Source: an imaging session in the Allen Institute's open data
# Motor cortex in a failing task: an ensemble that stays on until the mouse licks

For half an hour, a mouse could earn water only through the activity of one neuron in its motor cortex. It succeeded on 42 of 115 trials and did not get better. The many failures exposed something that a well-performed task would hide. Six other cells, nearly silent beforehand, were active together from the first trial and kept bursting through failed trials and the pauses between them. They fell quiet when the mouse began to lick, often before any water had come. After a reward they stayed off until the next trial, and took some 15 s in all to come back.

This looks like a circuit that is trying, yet it was no more active on successes than on failures. The neuron that controlled the water kept company with a different group of cells, and one of its most active moments came just after the mouse had finished drinking.

## The circuit and the task

The cells lay 125 µm deep in primary motor cortex, near the top of layer 2/3, in a five-month-old female mouse. The upper layers of motor cortex receive sensory and other long-range input and pass their activity to the deep layers that send commands to the brainstem and spinal cord. Excitatory neurons carried the slow calcium indicator GCaMP6s, which brightens when a cell fires. Twenty-one cells chosen by the experimenter were followed at 19 frames per second, for 3.4 minutes before the task and 29 minutes during it.

Activity is given as ΔF/F, the fractional rise in brightness above a cell's baseline. A value of 1 is a doubling, and a value near 0.1 is hard to tell from silence.

One cell, the conditioned neuron, drove a motorised water spout. Each trial began with the spout withdrawing and a tone sounding. When the neuron's brightness exceeded a threshold, the spout stepped towards the mouth, faster for brighter signals. Eleven steps, or 6 mm, within 10 s made water available at the next lick, although the tongue could reach the spout a little earlier. After both outcomes a light, labelled a masking flash, came on for about 2.5 s. The next trial waited for the neuron to be quiet, and typically began 7 s after a reward or 5 s after a failure.

In published work on this task, mice usually raise the conditioned neuron's activity within minutes, about 2.2-fold by the fortieth trial, while most other neurons change little (Daie et al., 2026, bioRxiv preprint). The measurements below all come from this one session, and the mechanisms offered for them are untested.

## 1. Six cells burst together during the task

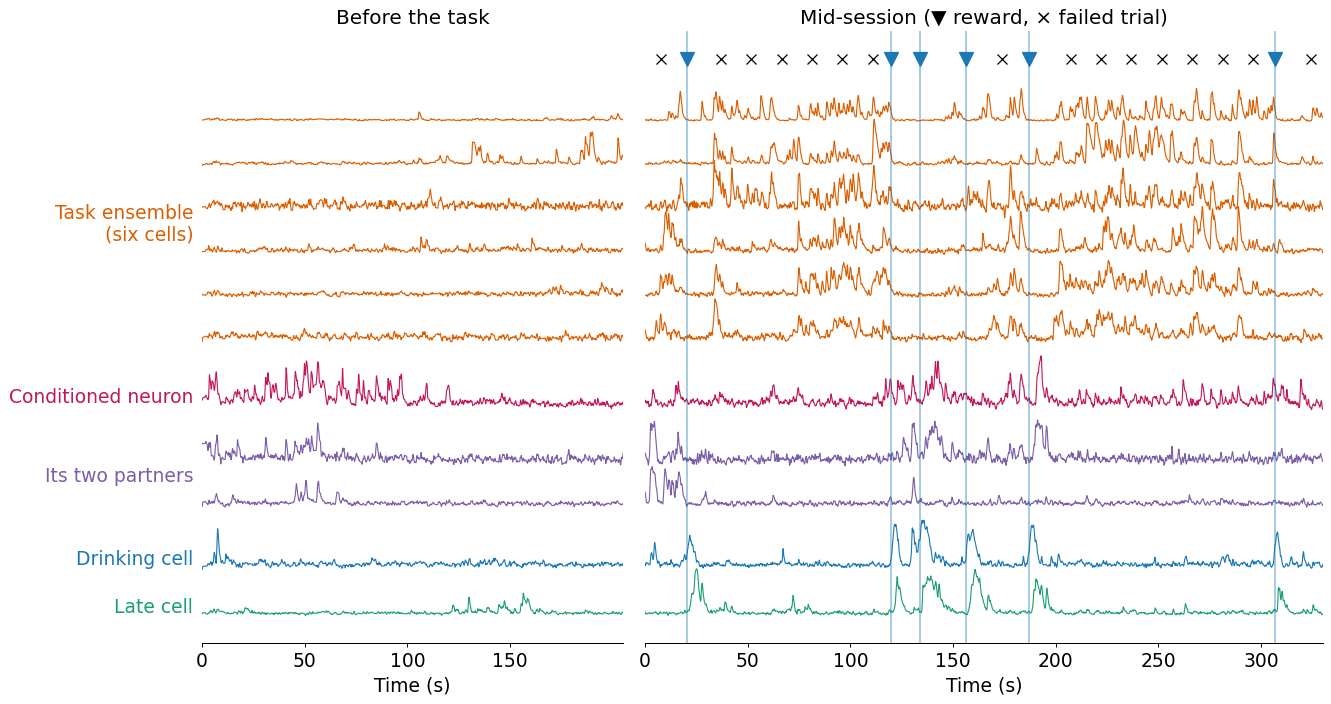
Before the task, the six cells drawn in orange averaged 0.14 ΔF/F, and only one of them produced a run of large bursts. With so little activity to share, they had a mean pairwise correlation of 0.05. During the task they averaged 0.49, while the other 15 cells nearly doubled their activity. The six also burst together, with a mean correlation of 0.50, against 0.06 for a typical pair in the sample. The same six cells stood out as a group in each half of the session. I will call them the task ensemble. (In the figure, each cell is scaled to its own peak during the task.)

The ensemble was already strongly active in the first 10 s of the first trial, at 0.92, before any reward had been earned. That day's rewards therefore did not build it. It probably shares an input that arrives when the mouse engages with the task, perhaps amplified by connections among its members. Earlier training could have shaped that input, but the mouse's training history is not in this record.

## 2. The ensemble stops when licking starts, and stays off after water

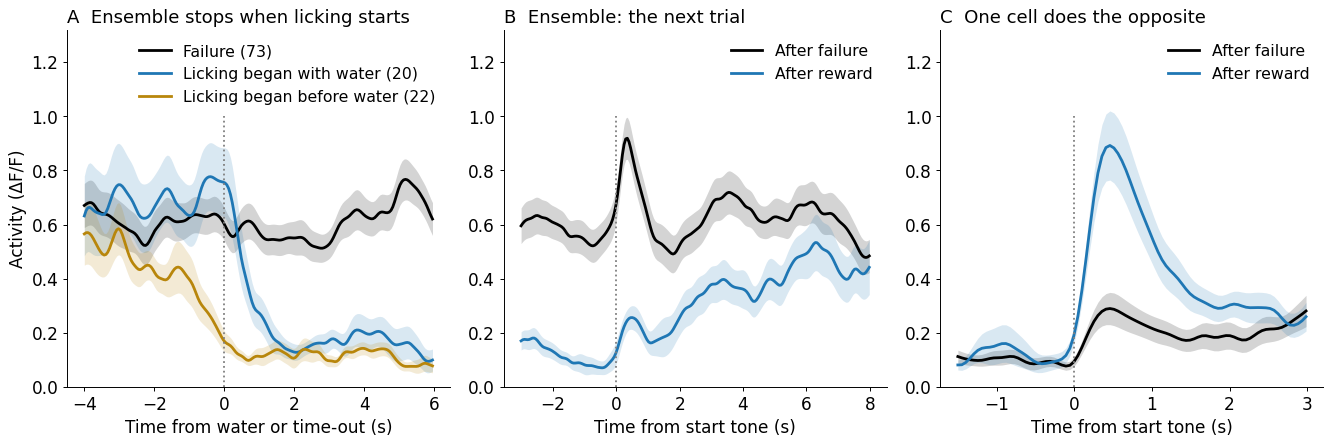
The ensemble fell from 0.57 in the seconds before reward to 0.14 one to four seconds afterwards, which is its level before the task. It fell after 39 of the 42 rewards. When a trial ran out of time, it barely changed, going from 0.60 to 0.56. It kept bursting through the pause, when no activity could move the spout.

Water was not needed to start the fall (panel A; shading shows standard errors). On 22 rewarded trials the mouse began licking the approaching spout more than half a second early, typically by just over a second. The ensemble dropped from 0.55 before the first lick to 0.21 just before the water came, and it fell on 21 of the 22. On the other 20 trials, licking and water began almost together. There the ensemble was still at 0.76 when water arrived, and most of its drop took the next second.

Licking without water had a weaker effect. In 18 dry bouts the ensemble dipped from 0.54 to 0.33. Four to seven seconds later it stood at 0.59, but a new trial had usually begun by then. Counting only the time before the next tone, it stood at 0.25 (ten bouts), against 0.11 after water. Dry bouts lasted only about 1 s, against 3 s for drinking, so the deeper silence could come from the water or from the longer licking.

The silence after water far outlasted the licking. The ensemble was half recovered about 12 s after reward and near its usual level at 15 s, well into the next trial. Its return may depend on that trial starting. On the five occasions when the tone was delayed until 9 to 15 s after reward, the ensemble was still silent just before it (0.02). At the same delays with a trial under way, it had reached 0.32.

Suppression was the commonest change around reward in this sample. Twelve of the 21 cells dimmed and five brightened, beyond what randomly shifted reward times produced.

Two mechanisms could explain the switch. Licking might recruit local inhibitory neurons, which were not visible here. Or turning to the spout might end the behavioural state that supplies the ensemble's drive, such as straining or moving the forelimbs. The long silence after the last lick makes me favour a change of state.

## 3. The last outcome shapes which cells answer the next trial

Because the ensemble stayed off after water, trials began from two different conditions (panel B). In the second before the tone it stood at 0.53 after a failure and 0.07 after a reward. The activity of all 21 cells in that second identified the previous outcome in held-out trials with a score of 0.94, where 0.5 is chance and 1 is perfect. The ensemble alone scored 0.86, and the fading signal of one cell active late in drinking did as well. Four to five seconds into the new trial the score for all cells was still 0.76.

The ensemble did not count failures. It stood at 0.44 after one, 0.71 after two and 0.53 after three or more, with no steady trend. It behaved like a state that drinking resets, and showed no sign of mounting frustration.

Twelve of the 21 cells brightened at the start of a trial, and history altered some of these responses. The ensemble rose by 0.33 after a failure and 0.17 after a reward, a difference on the edge of significance. One cell outside the ensemble did the opposite, and much more clearly (panel C). From nearly identical starting levels, it rose by 0.68 after a reward and 0.16 after a failure. It gave a large response on 24 of 41 starts that followed reward, and on 10 of 73 that followed failure.

The spout has farther to withdraw after a success, so this cell might simply sense a larger movement. However, it rose by only 0.16 after the 19 near misses, when the spout had stopped one or two steps short. Nor was a quiet ensemble enough to release it: on the 23 starts after failure when the ensemble happened to be quiet, the cell rose by 0.09. Its response was larger on starts when the brain shifted more (rank correlation 0.56), a hint that the mouse moved. My guess is that it follows the mouse's reaction to losing a spout that has just given water.

Outcome signals are known in layer 2/3 of mouse motor cortex during reaching, where the previous outcome also marks the starting state of layer 5 (Levy et al., 2020, Neuron). Here a similar trace appears in a task that requires no limb movement. It had no measurable benefit. Success was 29% after a reward and 41% after a failure, a difference within chance, and activity before the tone did not predict the coming outcome (score 0.55).

## 4. Cells take turns during drinking, and one builds as it ends

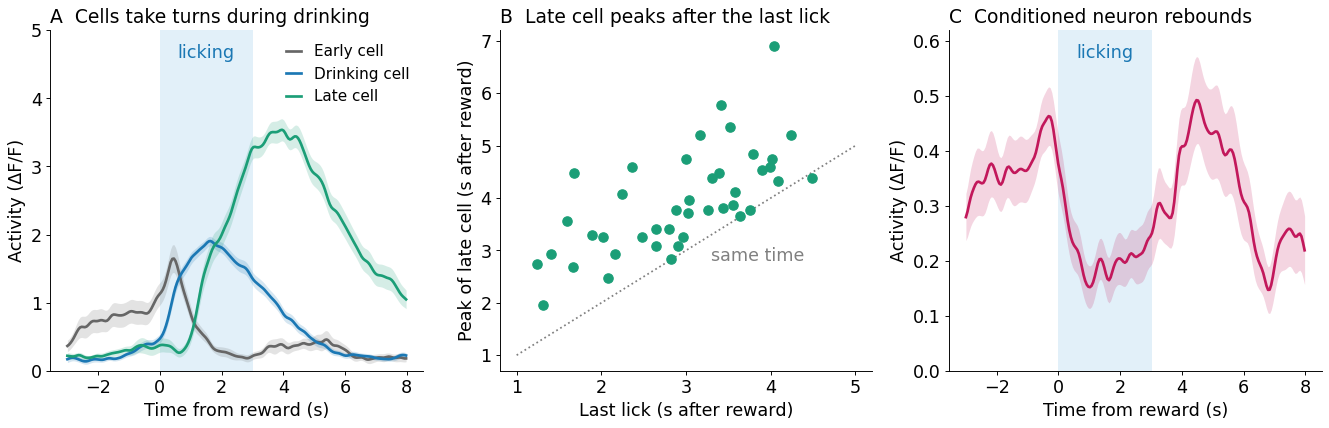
As the ensemble fell silent, other cells peaked in sequence (panel A). An early cell, often active before the water came, peaked 0.4 s after reward, clearly so on about half of the rewards. It reached 2.1 ΔF/F when the mouse had been licking in advance and 0.8 when it had not. A drinking cell peaked at 1.6 s, reached 1.9 and responded on 40 of 42 rewards. A late cell stayed quiet for the first second and then climbed to 3.5 at 3.9 s. It responded to all 42 rewards, and it peaked after the drinking cell every time.

The two reliable cells kept time differently. Drinking lasted between 1.2 and 4.5 s. The drinking cell's peak did not move with that duration (rank correlation 0.06). The late cell's peak did (0.70), arriving a median of 0.8 s after the last lick (panel B). Its delay is therefore more than a fixed lag of the indicator, and it cannot be set by the light, which always came on about 2.2 s after reward. The cell began firing well before licking stopped, however. It was typically halfway to its peak 0.9 s before the last lick, and four fifths of the way by that lick.

Both cells reached only about a fifth of their rewarded level during dry licking. For the drinking cell, lick number does not seem to explain this. Five of the six most vigorous dry bouts, with eight or nine licks in 2 s, left it at or below 0.54. The three weakest rewarded bouts, with ten or eleven licks, drove it to 1.6 or more. The exception was a vigorous bout after the very first trial, which activated it although no water was logged.

These cells probably follow successive parts of consumption. The drinking cell may receive input about water in the mouth or rhythmic lapping. The late cell may accompany the winding down of a drink, such as swallowing or a change of posture. Neither needs to encode the value of the reward.

## 5. The conditioned neuron belongs to another group

The conditioned neuron had two partners, drawn in purple in the first figure. Before the task it correlated with them at 0.68 and 0.60, and with no other cell above 0.30. During the task they remained its two closest companions, at 0.40 and 0.28. The partners had no control over the spout, but as this link predicts, they were more active on successful trials than on failed ones, 0.47 against 0.26.

The task ensemble showed no such difference: 0.55 on successes and 0.57 on failures. It was not disconnected from the conditioned neuron, because their brief fluctuations correlated at 0.35, about as strongly as those of the neuron and its partners (0.37). During an average ensemble burst, the neuron rose from 0.15 to 0.35 for about a second. The distinction lay in slow changes lasting several seconds or more. On that scale the neuron followed its partners (0.36) and did not follow the ensemble (−0.12). A spell of high ensemble activity thus brought no sustained lift in the one cell that mattered.

The neuron also fired at an unhelpful moment (panel C of the drinking figure). It averaged 0.42 in the last second of the spout's approach, dropped to 0.20 during drinking, and rebounded to 0.45 four to five seconds after reward. It rose from the dip on 32 of 42 rewards, although a minority of large bursts inflates the average. The light was on or just ending at that time, but at the same point in the light after failures the neuron reached only 0.22.

A plausible arrangement is that the neuron shares brief inputs with the ensemble, while a separate slow input sets its excitability and that of its partners. The rebound could be a release from suppression as drinking ends. Rapid learning tends to preserve existing correlations in motor cortex (reviewed by Daie et al.), so a neuron outside the group that the mouse readily engages may be hard to recruit. One session cannot show that this caused the poor performance.

## 6. The neuron's own fluctuations can account for the rewards

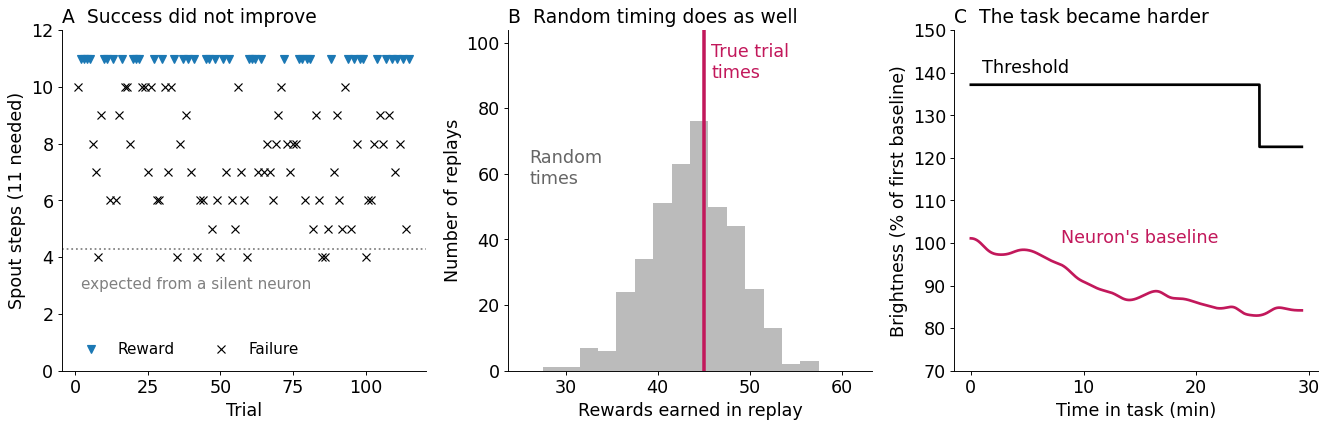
Success ran at 41%, 35% and 30% over three successive blocks of the first 101 trials, a decline within chance. It was 43% in the last 14 trials, after the threshold had been lowered (panel A).

The neuron gained nothing measurable from the timing of its activity. A model of the spout, driven by the recorded signal, reproduced the outcome of 108 of the 115 trials and earned 45 rewards. Fed with stretches of the same signal from random nearby times, it earned 44 on average, with 95% of replays between 34 and 52 (panel B). This leaves room for effort that ignored the trials' timing. But even the activity recorded before the task would have succeeded in 9 of 18 ten-second stretches, all within one active spell of about 100 s. The conditioned neuron was the only one of the 21 cells that was less active during the task than before it (0.23 against 0.30), although it may have been chosen because of that spell.

Some evidence does point to weak learning. The neuron's activity within trials rose from 0.19 to 0.26 across the three blocks. This was the most positive trend of any cell, and most of the others declined slightly. The median time to success also shortened from 8.4 to 5.8 s. Neither change was clearly beyond chance (p of about 0.1 and 0.07), and the neuron's activity rose just as much between trials.

Two features of the feedback may have worked against the mouse. First, the spout crept forward about one step every 3 s even when the signal stayed below threshold, and measurement noise added occasional steps. A silent neuron would have received about four of the eleven steps, though never a reward. Second, the neuron's baseline faded by 17%, probably through bleaching or a drift of focus, while the other cells faded by about 12%. The rise needed to reach threshold therefore grew from 37% to 65% of baseline (panel C). With the fading undone, the model earned roughly 20 rewards in each of the three blocks, instead of 17, 12 and 9. Fading can explain the decline in success, but it was not hiding a large improvement.

## What else could produce these patterns

The masking light had little effect of its own, apart from a small leak into the detector that was subtracted. On the 73 failed trials, where drinking does not interfere, none of the 21 cells changed significantly in the second after it came on or went off. One cell dimmed more slowly, which could equally reflect the end of the trial.

The brain shifted by 1 to 2.5 µm around each reward. Discounting the measured motion left all five reward-activated cells intact, along with the ensemble's difference between trial starts (0.49 after failure, 0.10 after reward). Five to eight of the twelve suppressed cells remained individually significant, depending on how motion was modelled, so twelve may be an overcount. That test is severe, because licking and brain motion occur together.

Background glow from surrounding tissue was not removed and may inflate correlations. It cannot easily make some cells brighten while others dim, or give them peaks seconds apart. No two signals shared enough noise to be copies of each other, although two could be separate parts of one neuron.

The largest unknown is the body. Uninstructed movements shape activity across much of the mouse brain (Wang et al., 2025, Nature Neuroscience), and no measurements of the limbs, face or pupil were available here. Licks registered only when the tongue touched the spout. The ensemble did not track the brain's jitter (correlation −0.04), but that is a crude gauge of movement. Its trace of the last outcome may well be carried by what the mouse does after water. Whatever carries it, this patch of cortex started each trial in a state set by the last outcome, and that state had little lasting hold on the neuron that could earn the next reward.

